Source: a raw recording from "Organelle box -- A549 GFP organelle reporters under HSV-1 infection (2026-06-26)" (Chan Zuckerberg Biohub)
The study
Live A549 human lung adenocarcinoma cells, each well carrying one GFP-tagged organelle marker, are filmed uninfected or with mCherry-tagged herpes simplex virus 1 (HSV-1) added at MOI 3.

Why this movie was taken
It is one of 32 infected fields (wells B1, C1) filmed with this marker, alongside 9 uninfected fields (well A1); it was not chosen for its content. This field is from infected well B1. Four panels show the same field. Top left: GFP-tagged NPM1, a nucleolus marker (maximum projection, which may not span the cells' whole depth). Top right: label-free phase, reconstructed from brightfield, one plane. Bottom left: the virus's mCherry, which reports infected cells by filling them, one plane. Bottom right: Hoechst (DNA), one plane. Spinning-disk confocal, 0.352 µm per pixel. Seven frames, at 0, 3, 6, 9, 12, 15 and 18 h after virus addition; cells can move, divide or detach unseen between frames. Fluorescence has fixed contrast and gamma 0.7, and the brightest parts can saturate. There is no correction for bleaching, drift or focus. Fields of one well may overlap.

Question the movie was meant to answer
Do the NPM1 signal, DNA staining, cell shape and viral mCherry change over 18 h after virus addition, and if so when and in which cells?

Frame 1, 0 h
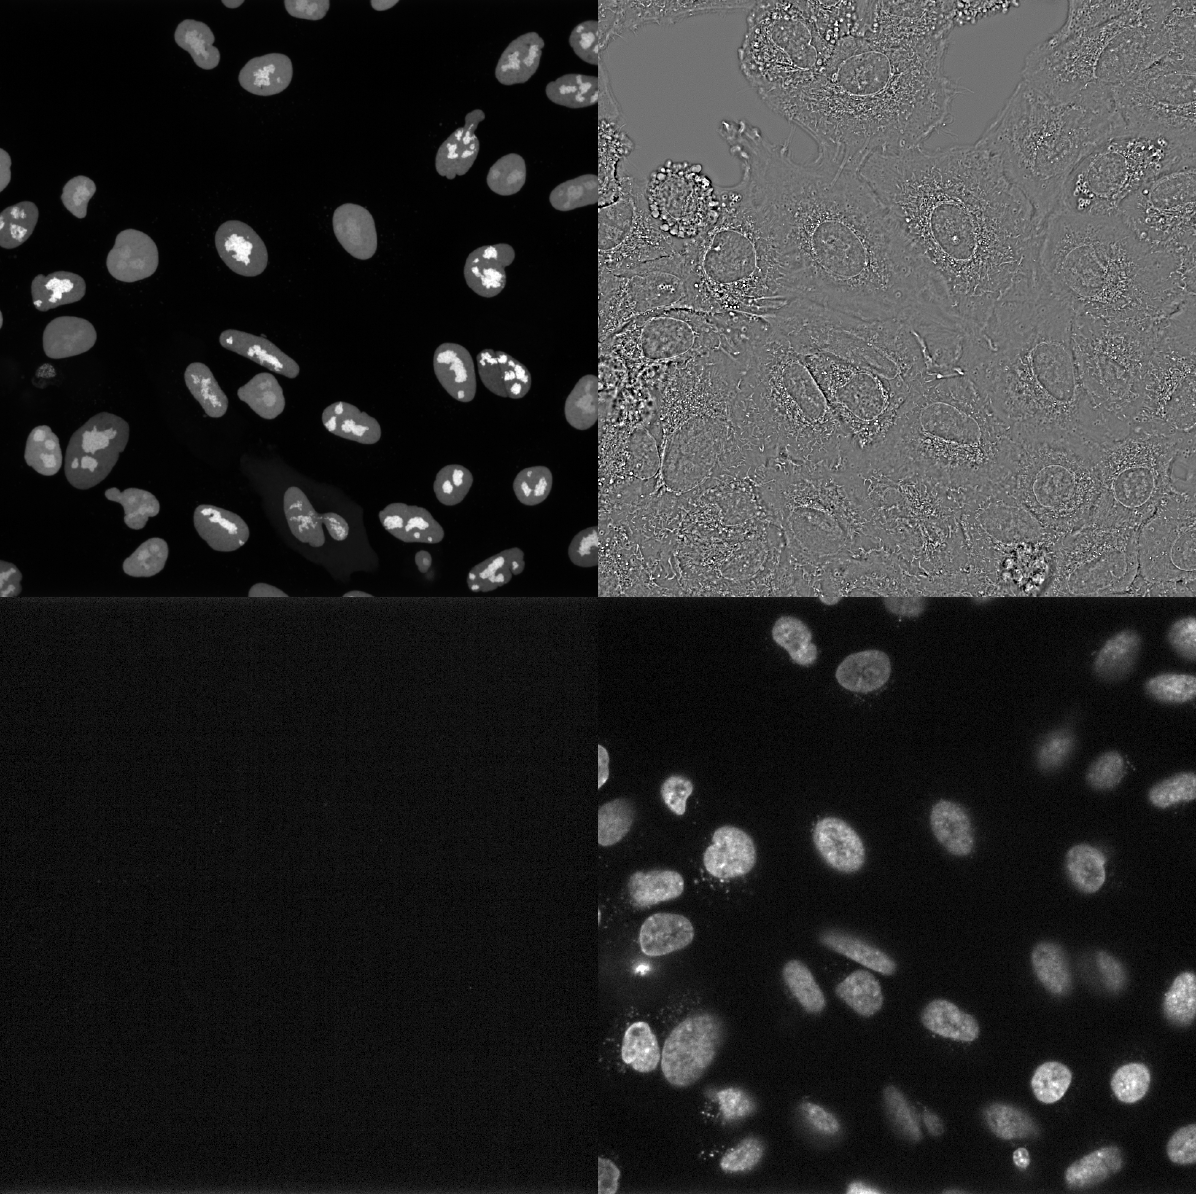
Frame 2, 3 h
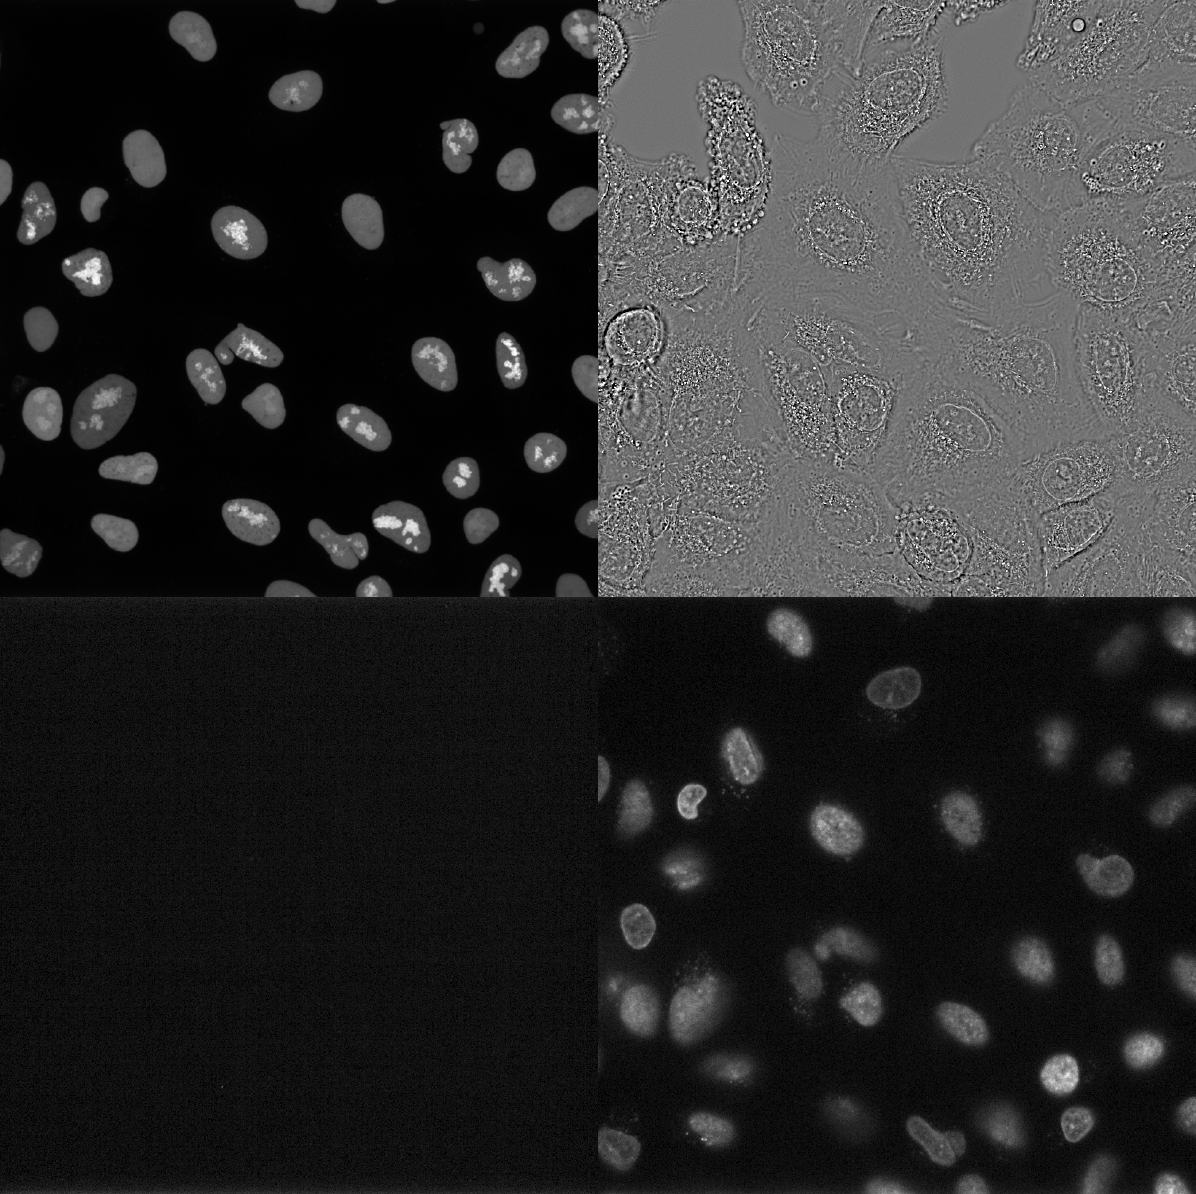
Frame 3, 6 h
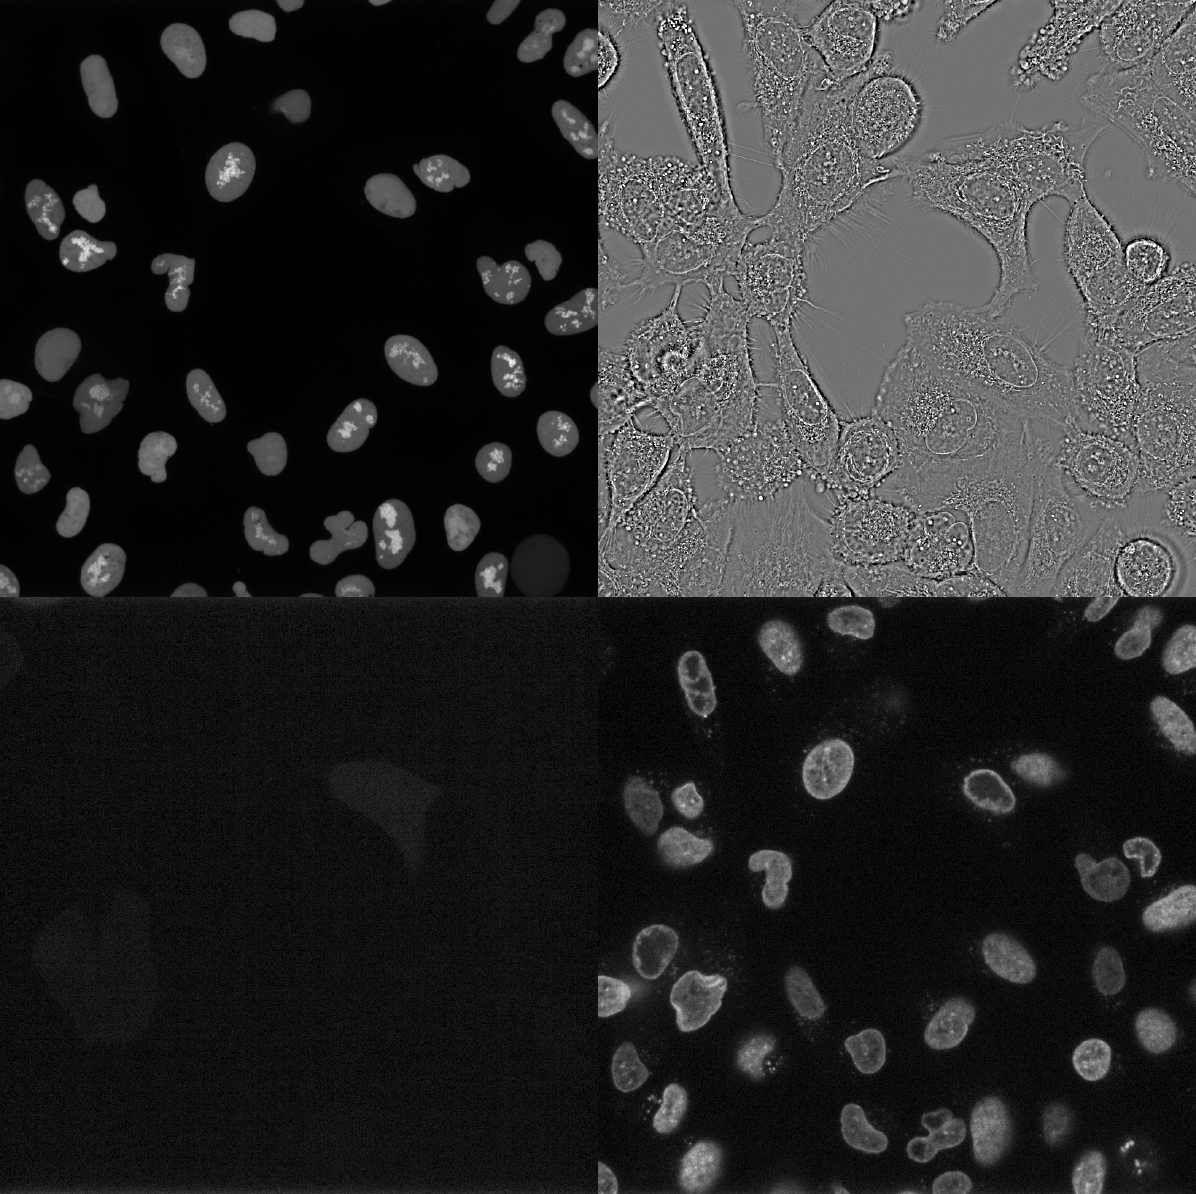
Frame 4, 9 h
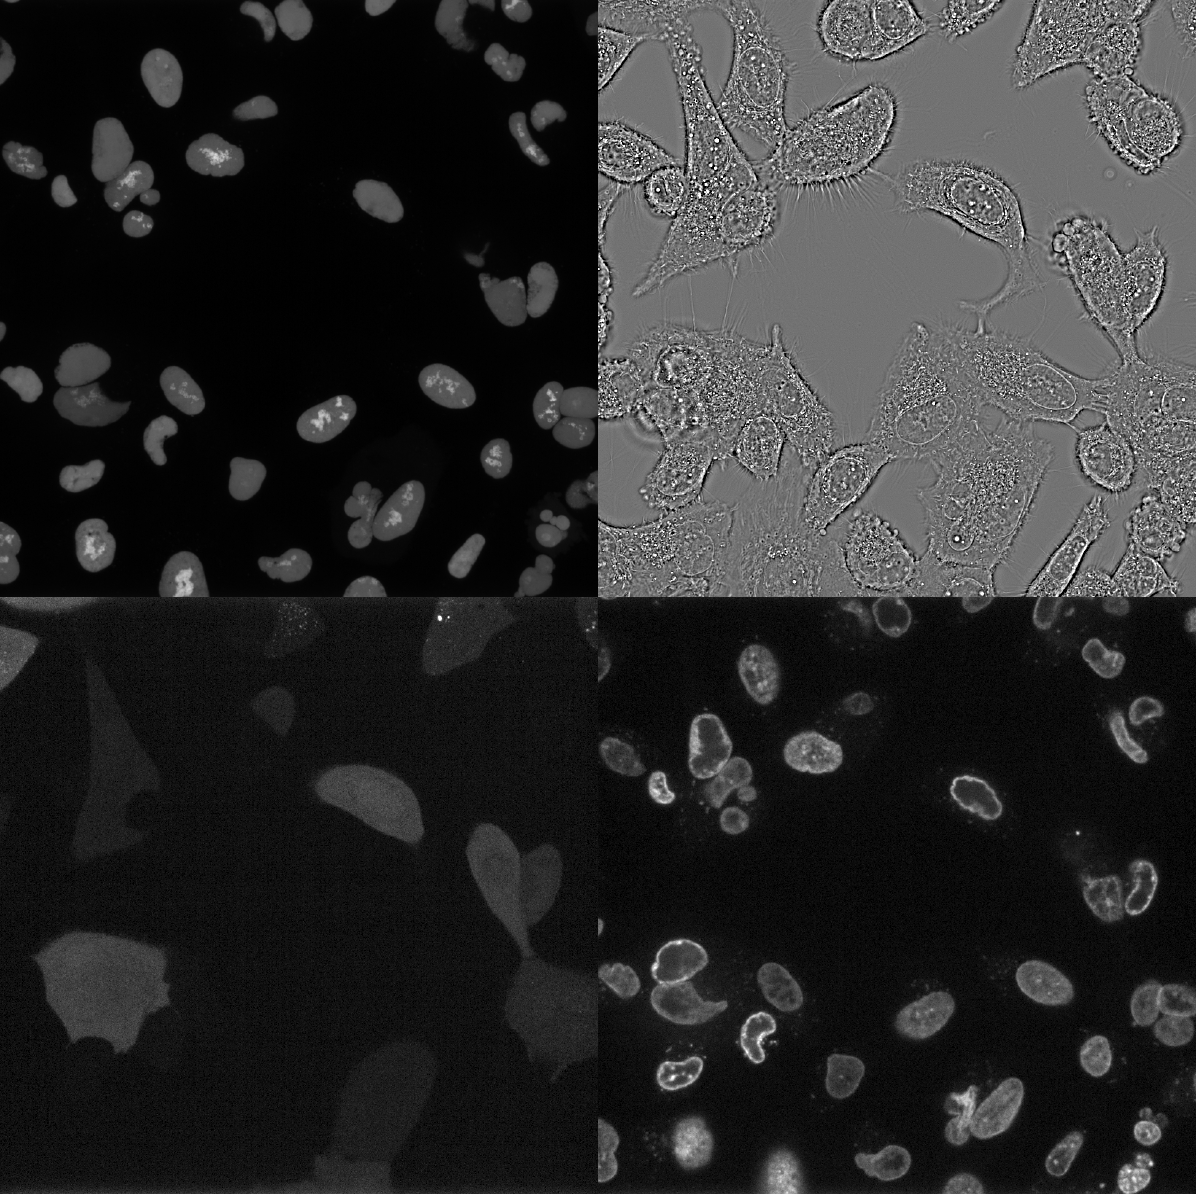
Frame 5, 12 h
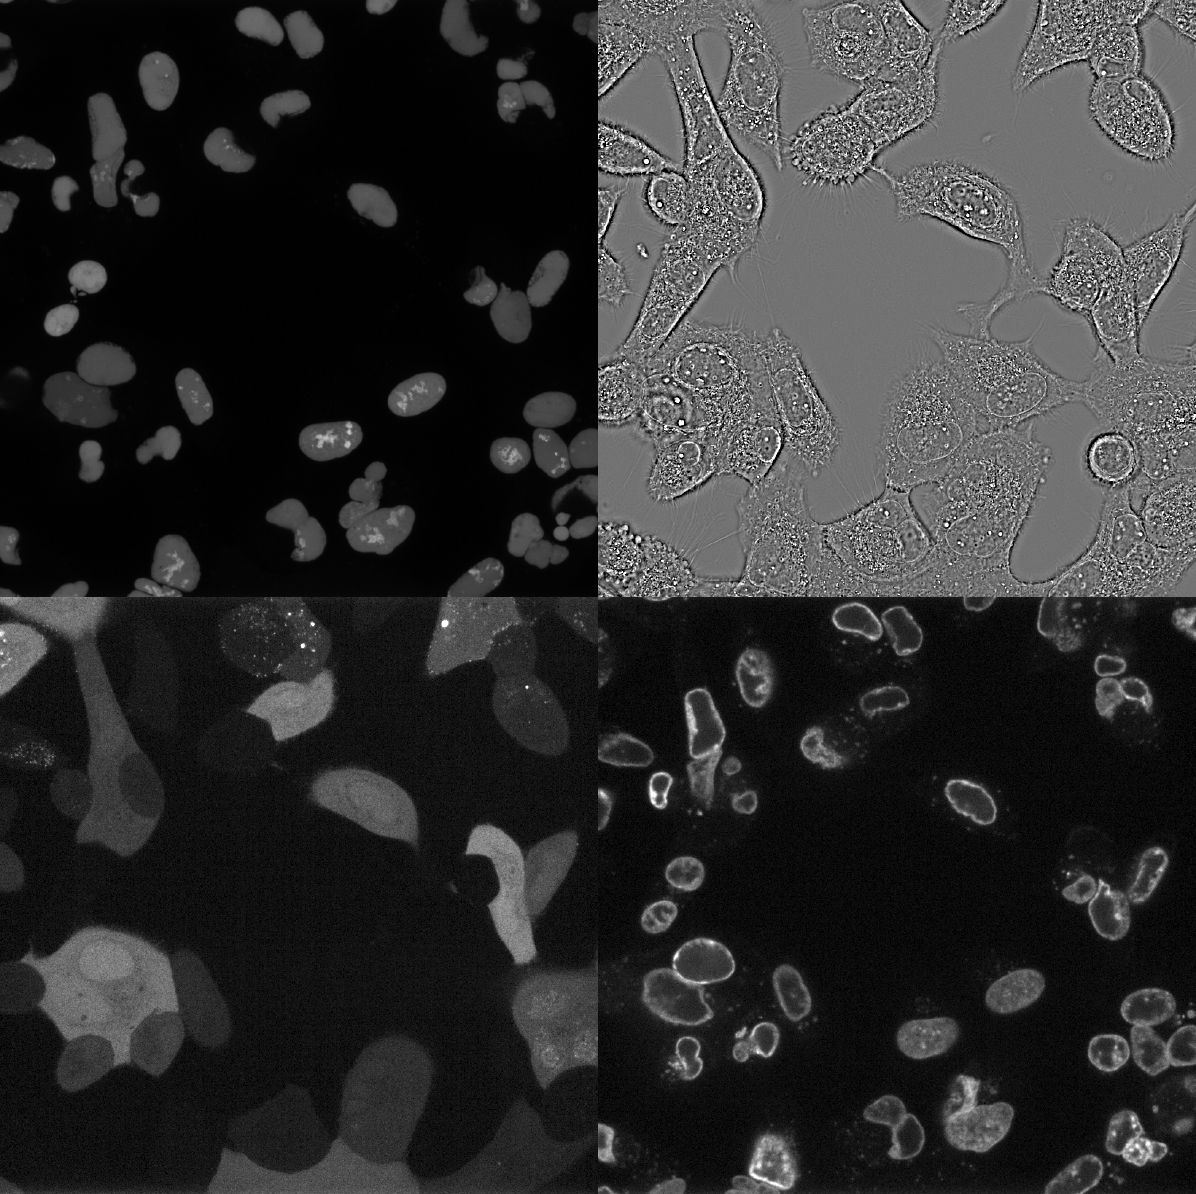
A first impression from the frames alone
Nucleoli loosen together at 3 h, even in cells that show no reporter until many hours later. Frames: solid, lobed NPM1 nucleoli become granular in many nuclei by 3 h. The nucleus I follow as the lower central holdout is among them, yet its mCherry is only faintly detectable at 18 h and its DNA is still textured at 15 h. Reporter onset is staggered over at least 12 h, but the first nucleolar change is nearly synchronous. Inference: there may be two separate nucleolar responses. The first would be early, shared and partial, caused by incoming virion components, signalling or inoculum conditions. The second would be late and complete, linked to DNA rims in each cell. The notes treat them as one progression.

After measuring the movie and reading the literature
NPM1 fades from nucleoli before viral reporter appears
Three hours after herpes simplex virus was added, NPM1 stood out less from its surroundings in 79 of 104 tracked nuclei with clear nucleoli in infected wells, against 3 of 42 in the one uninfected well, although no cell yet showed the virus's red reporter.

What cannot be tested comes first. There was no mock inoculum, inactivated virus or immediate-early reporter, and the uninfected control is one well. What follows shows an association with the infected wells, not its cause.

In uninfected A549 cells NPM1 nucleoli stayed bright, solid and lobed. In infected wells they weakened by 3 h. NPM1 contrast fell beyond the control cut-off in 79 of 104 linked nuclei with clear nucleoli, 21 of 22 in this movie, against 3 of 42 controls; 47 of 104 fell further than any control nucleus. It repeats in three other infected movies. The change in shape is less general: 60 of 104 thinned and 32 of 104 gained gaps. Ten of 104 gained contrast, and perimeter irregularity did not differ from controls. 'Nucleoli loosen together' is therefore too strong; fading is common, granulation is not universal.

All 104 were reporter-negative at 3 h. Nuclei whose reporter came by 9 h and those whose reporter came at 12 h or later passed the cut-off in 11/18 and 10/14 cases, so no dependence on reporter timing was detected, in a small sample. The cited lower holdout dimmed but remained compact at 3 h; the upper one became granular.

Two separate responses are not established. Loss is steeper as reporter appears (9-12 h: 17/22 versus 2/8), and the lower holdout paused and then collapsed. But only 3 of 14 late-onset tracks paused; the rest kept declining, as did 44 of 57 reporter-negative nuclei at 3-6 h. One process running at different speeds explains most cells. Since MOI 3 should infect about 95% of cells, a common early change needs no shared signal.

Bleaching and display cannot change a ratio only in infected wells, and nuclear area at 3 h does not suggest flattening. The projection may still miss depth and does not conserve signal. Nucleoplasmic NPM1 did not rise and mean nuclear signal fell, so where the protein went is unknown. Infected nucleoli were already slightly thinner at 0 h, leaving room for a well effect.

HSV-1 dispersal of NPM1 is known. The nearest paper opened places marked change after 8-14 h; what remains new is partial loss of contrast by 3 h, before this reporter, in these A549 cells. CDK9 inhibition is a lead, untested here.

Conclusion: early fading is real and repeats; early infection is the likeliest cause (about 65%); a distinct shared response is about 15%.

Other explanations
1. Separate early response shared by exposed cells, not needing productive infection, then a second late response: about 15%. For: no detected link to reporter timing; lower holdout plateaued from 3 to 15 h (contrast 0.98 of its 3 h value), then fell to 0.26 in the interval when mCherry appeared. Against: of 14 late-onset tracks only 3 kept at least 85% of their 3 h contrast until the last negative frame; 11 had lost 20% or more. One continuous process at differing speeds fits most.
2. Inoculum, medium or well difference: about 17%. For: one uninfected well, mock not documented, 0 h difference. Against: two infected wells agree and contrast goes on to near-complete loss; nuclei matched for starting ratio still differ (ratio 1.6-2.5: 0.56 vs 0.92; above 3.5: 0.76 vs 0.94). The 2.5-3.5 bin has only two controls and is not testable.
3. Acquisition, projection or tracking: about 3%. The maximum projection may miss depth and does not conserve total signal, so totals are unreliable. Flattening or rounding by 3 h is not supported: median nuclear area changed +1, -3, +13, -3% in infected fields, +8, +4% in controls; areas do shrink in infected fields by 6 h. Controls are projected and scaled identically. Saturation at 0 h would hide, not create, lost contrast. Unlinked medians do not depend on tracking.

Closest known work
Nearest: PMC2885023 (opened at passages): HSV-1 MOI 5, HeLa, fixed; B23.1 (NPM1) still marks nucleoli at 7 h and is not markedly affected until after 8-14 h, citing Calle 2008. Same virus and protein. Left as new: a partial loss of NPM1 contrast by 3 h in live A549 cells, counted before reporter. Differences in cell, tag, dose and sensitivity may explain the timing.
PMC3019417 (opened): HSV-1 and UL24 disperse B23; no 3 h stage.
PMC10535440 (opened at passages): UL24 and nucleolin, 9 and 18 h.
PMC10374626 (opened at passages): multiplexed HSV-1 time course with a nucleolin marker; passages seen do not report this.
PMC6570482 (opened at passages): single-cell heterogeneity, abortive infection; no nucleoli in passages seen.
PMC10723795 (opened at passages): CDK inhibitor disperses nucleolin in 2-3 h; drug, not virus.
PMC4169428 (not opened, abstract): ICP22 inhibits CDK9.

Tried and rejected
Needed tests that cannot be run: mock inoculum, UV-inactivated virus, inhibitor, immediate-early reporter, finer sampling. Run and against the two-response reading: pause in late cells, 3/14; continued loss in reporter-negative cells at 3-6 h, 44/57 past the control cut-off. Run and null: early-onset cells changing more, p=0.30; perimeter, p=0.13. Fixed 1.3x threshold replaced because it mixes dimming with shape. My earlier draft called nuclear GFP loss similar to controls; it is not (0.85 vs 0.95). Tracks are automatic, checked by eye only in part of main; at least one C_1_6 track has a non-monotonic ratio and may be mislinked.

